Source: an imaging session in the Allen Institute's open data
# VIP cells that stay mostly quiet through an hour of familiar images and switch on when the images stop

Twelve inhibitory neurons in a mouse's primary visual cortex spent most of an hour close to silence while eight familiar photographs flashed on a screen. Then the flashes ended and the screen stayed grey. Within five seconds the cells had, on average, doubled their brightness, although the mouse had not taken a step. They remained active for all five minutes. The same grey screen, shown before the images, had done almost nothing while the mouse stood still.

These were VIP cells, named for the vasoactive intestinal peptide they make, and they are usually described as reporters of locomotion and arousal. Yet this mouse could walk for twenty seconds with a wide pupil and hardly engage them. Over half of their bursts during the images came when walking coincided with a break in the sequence, but most such coincidences did little. They behaved like a group held below a threshold, which movement brings closer and a visual event can cross.

## The circuit and the experiment

Other work supplies the wiring. VIP cells mainly inhibit somatostatin cells, which inhibit the excitatory pyramidal cells, so VIP activity can lift a brake on the cortex. Somatostatin cells inhibit VIP cells in return. Locomotion excites VIP cells, at least partly through acetylcholine (Fu and colleagues, Cell, 2014), though during visual stimulation it excites somatostatin cells too (Pakan and colleagues, eLife, 2016). High-contrast patterns tend to suppress VIP cells (Millman and colleagues, eLife, 2020). In mice doing the task used here, novel images drive VIP cells and familiar images suppress them. With familiar images their activity ramps up between flashes, and ramps further if a flash is left out (Garrett and colleagues, eLife, 2020).

This mouse, a 19-week-old male, had been trained to lick for water when a repeating image changed. It had seen the same eight images in 27 earlier sessions, but omitted flashes in only one. This was its first passive session: the sequence played without rewards, and the mouse was free to stand or walk on a disc.

Each image appeared for a quarter of a second, followed by half a second of grey. The hour contained 350 image changes and 181 omissions. Five minutes of grey came before and after it, and ten showings of a 30-second film closed the session.

The cells lay 175 micrometres deep, in layer 2/3, and carried the calcium indicator GCaMP6f. Eight were clear cell bodies and four were faint, possibly out-of-focus cells or their branches. "Activity" below means the percentage rise in fluorescence above resting level, averaged over the twelve, and responses are given in percentage points. A constant background makes this average understate the changes and favour the bright cells, and sparse firing may go unseen. Somatostatin cells, pyramidal cells and acetylcholine were not recorded, so every mechanism offered below is an inference.

## 1. The cells are quiet for long stretches and then burst together

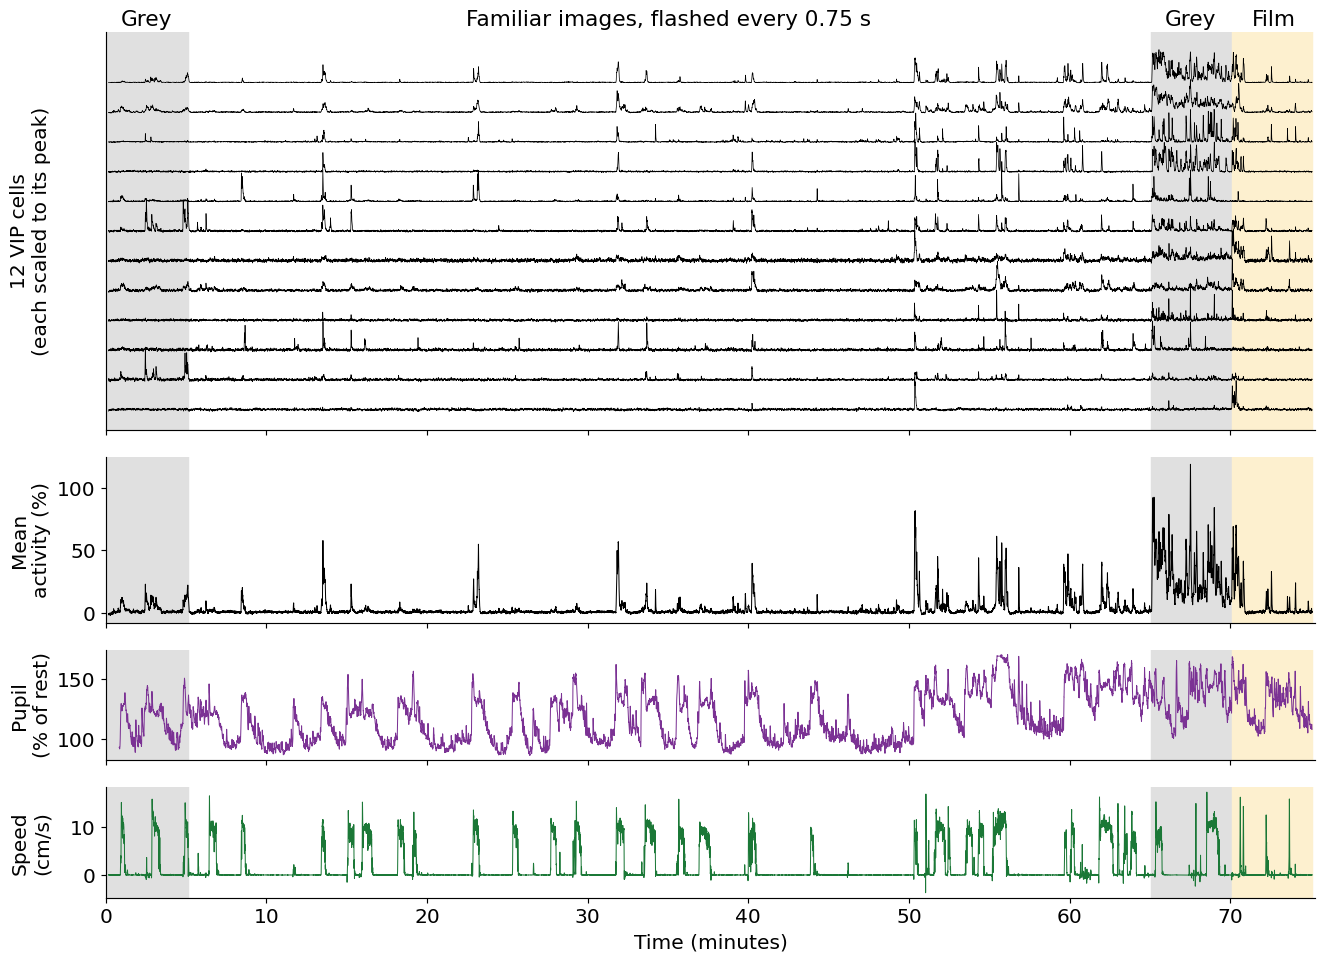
For 78% of the image hour, no cell stood clearly above its noise. The quiet was broken by 28 bursts in which mean activity exceeded 20%, and 18 of them came in the last quarter of the hour. A typical burst lasted 2.6 seconds and recruited eight or nine of the twelve cells. The longest lasted 12 seconds, and together they filled 3% of the hour. Pairs of cells had an average correlation of 0.37, or 0.33 with the glow of the surrounding tissue fully removed.

The mouse walked for a fifth of the hour, yet 24 of the 28 bursts began during walking. Mean activity was 8.0% in the walking mouse and 0.9% in the still one.

But the cells treated similar walks very differently. The mouse took 29 walks, typically 25 seconds long, all at an average of 6 to 10 centimetres per second. In eight of them activity never reached 10%, while in others it peaked between 50% and 90%. Across this narrow range, speed did not predict a walk's activity (rank correlation 0.10). Pupil size partly did (0.53), but the widest pupils came late, and before minute 50 the link was weak (0.16). The screen helped to set the timing: 19 of the 28 bursts began within about two seconds after an image change or an omission, where chance would put eight.

A shared input could produce such group bursts. So could local amplification, in which active VIP cells silence the somatostatin cells that restrain their neighbours. Some VIP cells also release acetylcholine onto other VIP cells (Granger and colleagues, eLife, 2020). This recording cannot choose among these routes.

## 2. The end of the images releases minutes of activity

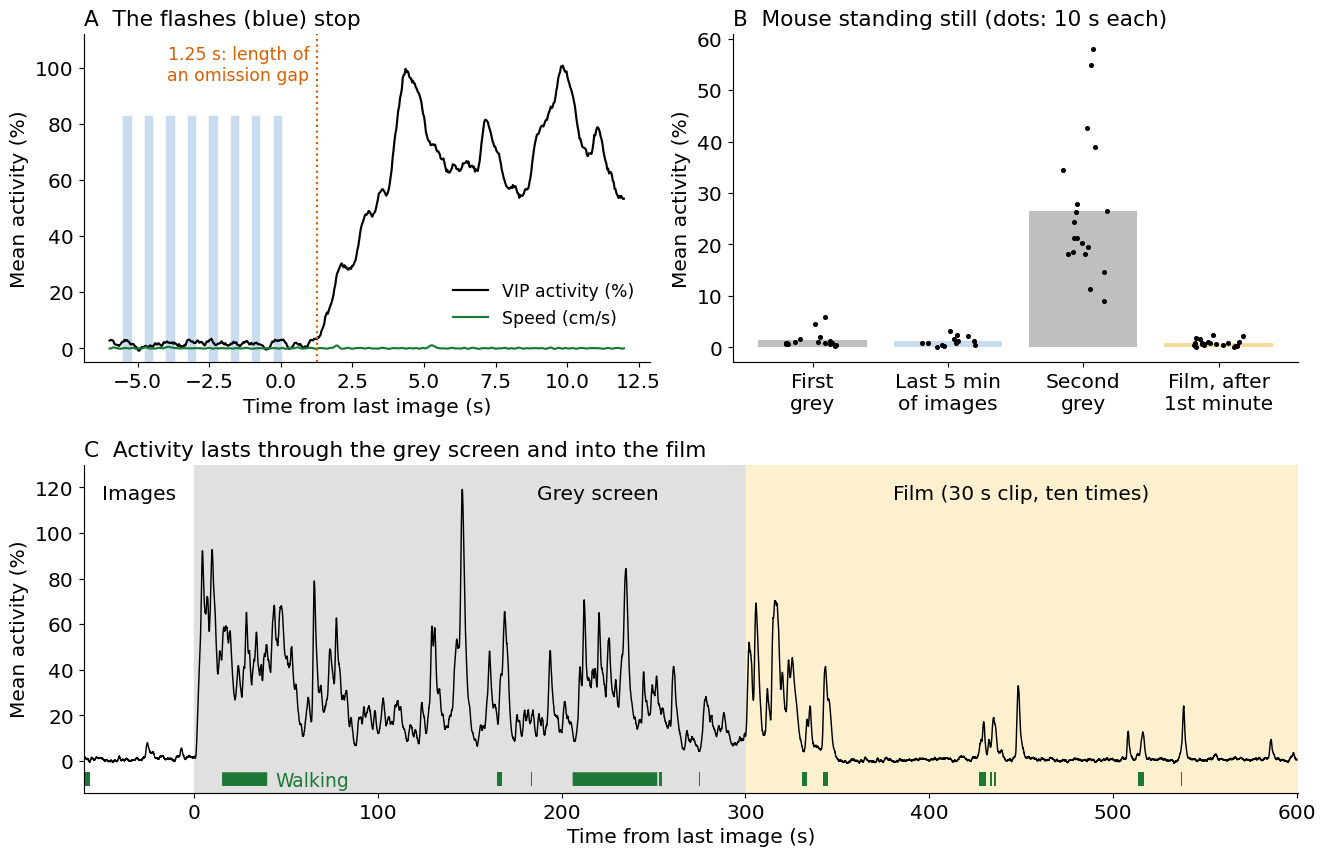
After the last image, the cells stayed near rest for 1.25 seconds, which is the length of the grey gap left by an omitted flash. They then climbed steeply, passing 10% at 1.5 seconds and reaching nearly 100% at about 4.5 seconds. The mouse did not move the disc appreciably for 13 seconds.

Activity averaged 47% in the first minute and was still 17% in the fifth. It stayed above 10% for nine-tenths of the period. All twelve cells were more active than in the preceding five minutes, although four bright ones supplied most of the signal. Two of these were active almost without pause, and the others came and went.

Walking does not explain this. With the mouse standing still, activity averaged 26% on the second grey screen, against 1.2% during the last five minutes of images and 1.5% on the first grey screen. Nor does arousal as the pupil reports it. The still mouse's pupil was smaller on the second grey screen than just before it, at 128% versus 139% of resting width, and activity remained at 26% even when the pupil was near rest. On the first grey screen the cells had followed the pupil closely (correlation 0.66). On the second they barely did (0.14).

Between the grey periods, apparent focus drift made cells up to three times brighter or about ten times dimmer against their background. But drift cannot produce a rise within seconds, cells that had dimmed switched on too, and the cells later returned to their earlier resting level. Removing the surrounding tissue's glow left the effect intact.

Pairs of cells were about as correlated on the grey screen (0.38) as during walks with images (0.42). The pairs most tightly linked in one condition tended to be so in the other (correlation 0.45, p = 0.003 against shuffled cell identities).

Simple removal of visual suppression is not a sufficient explanation, because the first grey screen was equally blank. Something had changed during the hour. One guess is that the circuit adapts to prolonged suppression, leaving the VIP cells to rebound when it ends. Another is that the end of a long-running sequence brings a sustained signal from other brain areas that the pupil does not reflect. A third is that the mouse's state, which shifted at about minute 50, had raised the cells' drive while the images held them down. The transition happened only once, so none is tested.

## 3. Activity rises as a film begins and then dies away

The film did not suppress the cells at once. Activity rose again, from 12% in the last half-minute of grey to 36% in the first showing. It fell to 9% in the second and 0.2% in the third. From the third showing onward, the cells of the still mouse averaged 0.8%.

The mouse jerked and its pupil widened about half a second before the film began, and the pupil narrowed as activity fell, so arousal probably contributed. However, three later showings with a pupil almost as wide as in the second produced only 0.8% to 2.9%, and a fourth produced 6.4%. The cells followed the film's content poorly: no cell's time course correlated by more than 0.21, on average, between showings.

One cell stood apart. It joined only five of the 28 bursts and averaged just 1.3% on the second grey screen, yet it averaged 21% during the first showing of the film. Its largest response, though, came in a burst at minute 50.

The fading would fit a response to a change of visual context, in line with the known preference of VIP cells for novel images. It could also be partly the tail of the grey-screen state.

## 4. Omissions excite the cells in every state, but most during walking

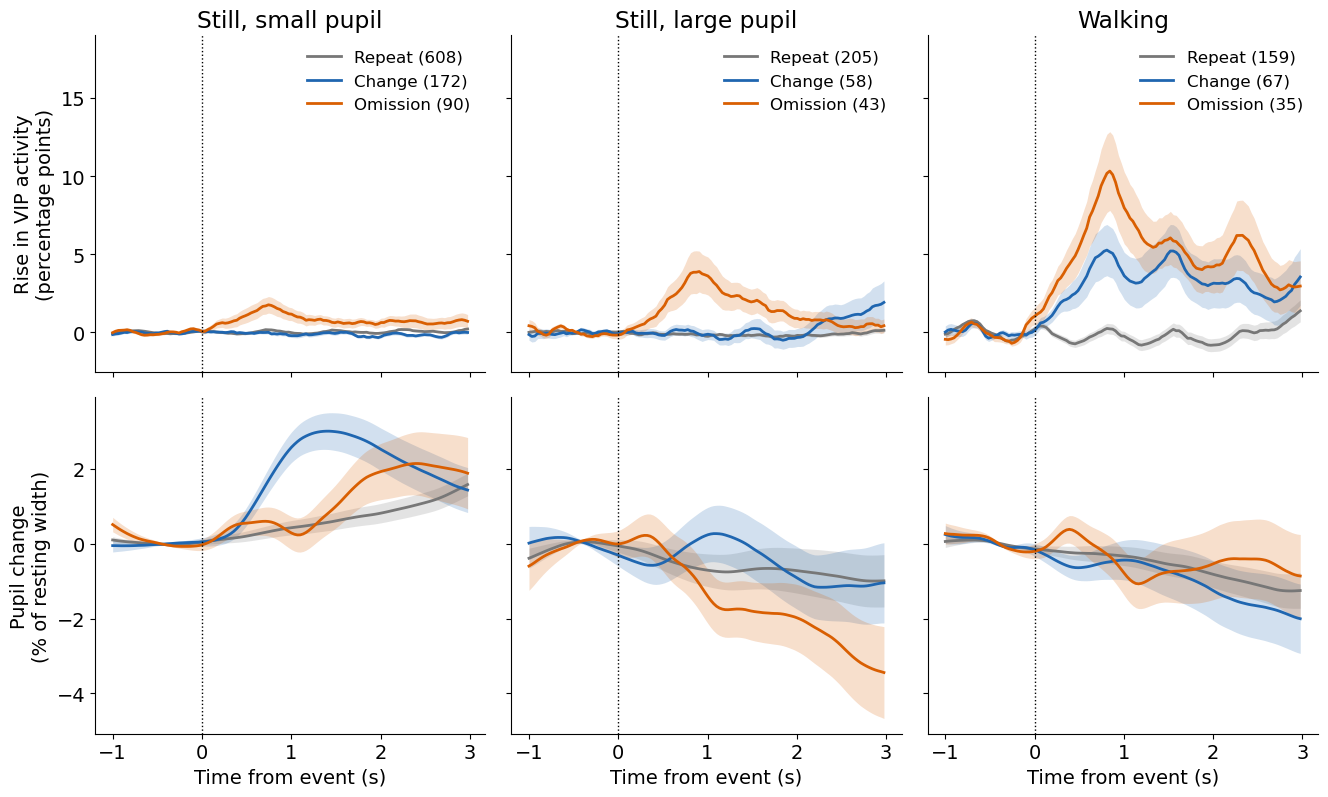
The figure shows means, standard errors and event counts, sorted by the mouse's state beforehand. The standard omission response was present without any reward. Ten of the twelve cells responded more to omissions than to ordinary repeats. Activity ramped up through the gap, peaked at 0.8 seconds, just after the next image arrived, and then fell.

The rise was 1.5 points in the still mouse with a small pupil, about 3 in the still mouse with a large pupil, and 8.6 during walking. The largest tenth of the responses supplied 63% of the total.

Time in the session mattered as much as walking. From about minute 50 the mouse was more alert, with a wide pupil 83% of the time compared with 35% before. Omissions during walking gave 3.1 points before this shift and 16.7 after it, from 21 and 14 events. In the still mouse they grew from 0.9 to 5.0. Within each period, walking raised the response three- to fourfold and a wide pupil alone added little. The growth appeared even in cells that drift had dimmed, so the cells were probably becoming more responsive before the images ended. Greater alertness and slow adaptation cannot be separated here.

The ramp need not be a prediction of the missing image. Electrical recordings in this task show visual cortical neurons ramping straight through the moment of omission, as an after-effect of the previous image (Nitzan and Buzsáki, Science Advances, 2025). Recovery from suppression, cut short by the next flash, would explain the shape seen here. The eruption after the final image may show that recovery uninterrupted.

## 5. An image change can ignite or boost a burst in the walking mouse

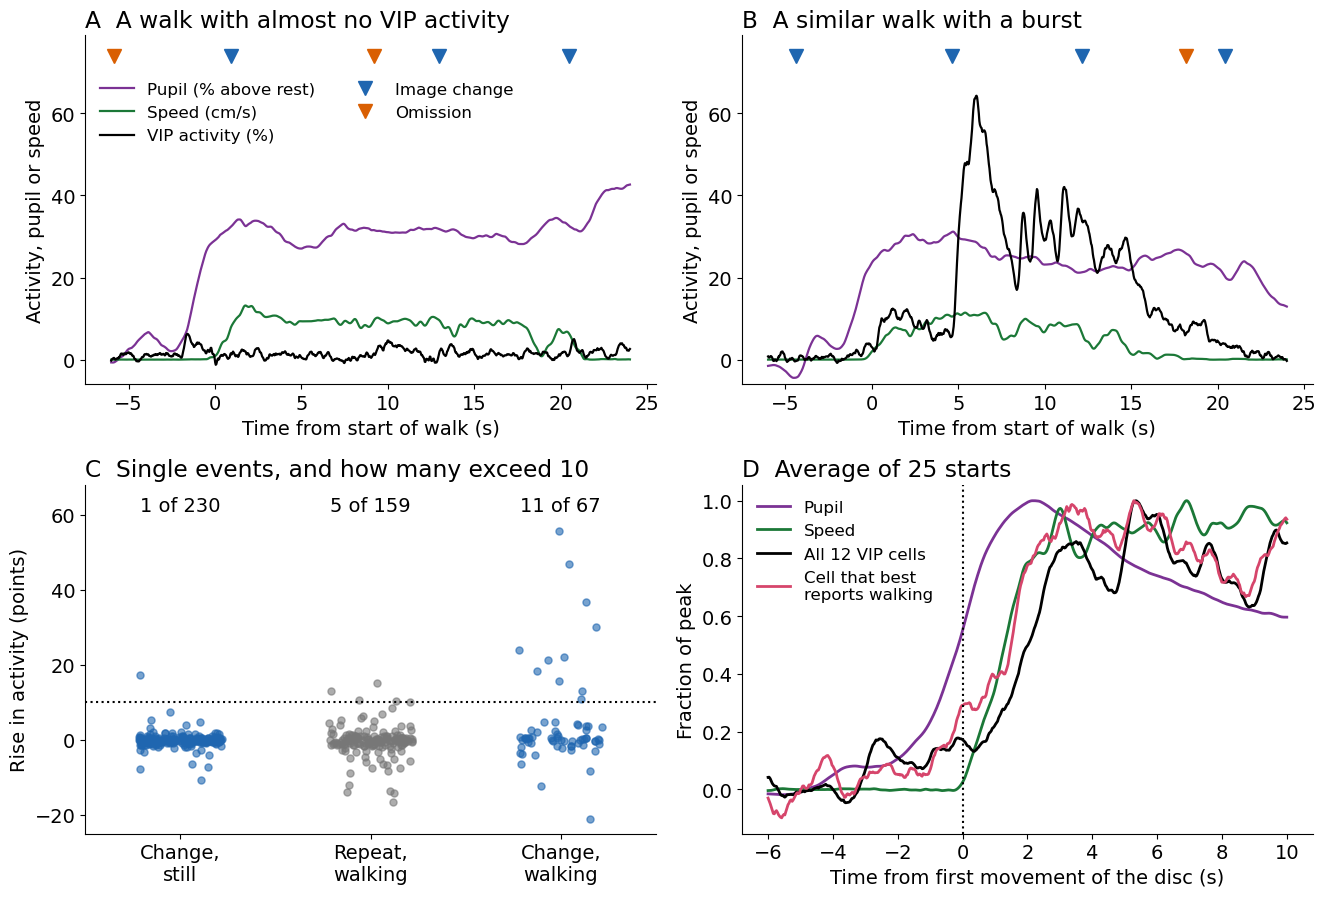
Familiar images are expected to suppress VIP cells or leave them quiet, and in the still mouse they did. Only one of 230 image changes raised activity by more than 10 points over the following two seconds or so, and on that occasion the mouse took a few steps. The mean response was −0.1, and a wide pupil made no difference. These counts leave out changes closely followed by an omission.

During walking, 11 of 67 changes crossed that level, compared with 5 of 159 ordinary repeats (p = 0.001). The eleven came from nine separate walks, and changes also outperformed repeats within the same walks (p = 0.001). The median change still did almost nothing, at 0.4 points, while the successful ones gave 11 to 55. Nine took off within about half a second, and activity typically stayed high for about five seconds.

The mouse did not speed up or dilate its pupil, on average, during these responses, and only one coincided with a large eye movement. The surrounding tissue's signal was less than a tenth of the cells' mean response. Neither speed, pupil size nor the identity of the new image reliably predicted which changes would succeed, but the cells' own activity gave a hint. Its median was 7% just before successes and 3% before failures, and four of the eleven boosted a burst already under way. Panels A and B contrast two similar walks.

A plausible mechanism is that a changed image recruits pyramidal cells that have not adapted, giving VIP cells a brief extra input. In the still mouse that input would be too weak. During walking it could sometimes tip the mutual inhibition between VIP and somatostatin cells in favour of VIP cells, which would then hold the advantage for seconds. In running mice, VIP cells are known to help amplify responses to unexpected images (Furutachi and colleagues, Nature, 2024). Whether these bursts do so is unknown. The indicator also exaggerates strong firing relative to weak firing, so the threshold may look sharper than it is.

## 6. The pupil registers changes that the VIP cells ignore

When the mouse stood still with a small pupil, a change widened the pupil by 3.1% of resting width, compared with about 0.5% after a repeat. The widening peaked at about 1.4 seconds and was similar in each third of the hour. It exceeded that after repeats for seven of the eight images, which argues against a simple effect of brightness. On these same trials no VIP cell increased its activity.

Omissions excited the VIP cells, but the pupil's widening over the same interval, 0.9%, was no different from that after repeats. A second later it had reached about 2%, still within the scatter, so a slower pupil response remains possible.

At first, then, the two signals favour different events. The pupil may retain an orienting response to the event that used to earn water, although a reflex to the new pattern is also possible. Either way, the pathway that dilates the pupil can be engaged without visibly recruiting these cells.

## 7. The cells follow the start of a walk and give little warning of it

Across 25 starts from rest, the pupil led the way (panel D above). It was half dilated as the disc first moved. Speed reached half of its peak after 1.3 seconds, and VIP activity after about 2. That last figure is loose, because five starts supplied three-quarters of the rise and in 14 the cells never gained 10 points. The cell that best reported walking rose almost with speed, at 1.5 seconds.

By the first movement, the pupil had already widened by a median of about 12% of resting width. In the preceding second VIP activity had risen by a median of only about 0.3 points, at the edge of statistical reliability. The average's early bump is not typical. The brain also shifted slightly in that second, so the mouse was probably already adjusting its posture.

The indicator is too fast to explain why the cells trailed the pupil. A modest drive may build with the walk itself, with bursts added at irregular times. The cells are unlikely to deliver the first message that the animal is about to move, at least while familiar images are on the screen.

## 8. One cell reports walking as well as the group, which says little about the picture

On stretches of the session held out for testing, the twelve cells distinguished walking from stillness with a score of 0.94, where 0.5 is chance and 1 is perfect. A randomly chosen cell scored 0.67, four cells 0.81 and eight 0.92. The best single cell also scored 0.92, and the other eleven together 0.88. That cell was clearly active for 60% of walking time, while no other exceeded a third. A graded locomotion signal thus exists beneath the bursts, but it is unevenly shared.

The group told an omission from a repeat with a score of 0.84 during walking and 0.72 during stillness. Here too the best cell did nearly as well as all twelve. For changes the scores were 0.70 and 0.56. The latter is barely above chance and may rest on a small dip in the cell that stood apart during the film.

The cells identified which of the eight images was showing on only 18% of flashes, against 12.5% by chance. Even that is doubtful, because a trace of screen light reached the microscope and the background alone identified the images better. Cells that pool input from many differently tuned neighbours would be expected to lose image identity in this way.

## What this suggests about the circuit

In this one mouse, VIP activity varied with three things: whether the animal was walking, whether the sequence had just been broken, and how far the session had progressed. During the familiar images, the first two coincided for only 6% of the time but accounted for 16 of the 28 bursts. Once the hour of images had ended, the cells needed no walking at all.

If these cells disinhibit their neighbours as VIP cells do elsewhere, the cortex received strong release in rare episodes of a few seconds, and then almost continuously when the images stopped. The two grey screens looked identical, but they found this circuit in very different states. Whether the hour of images caused that difference remains open.

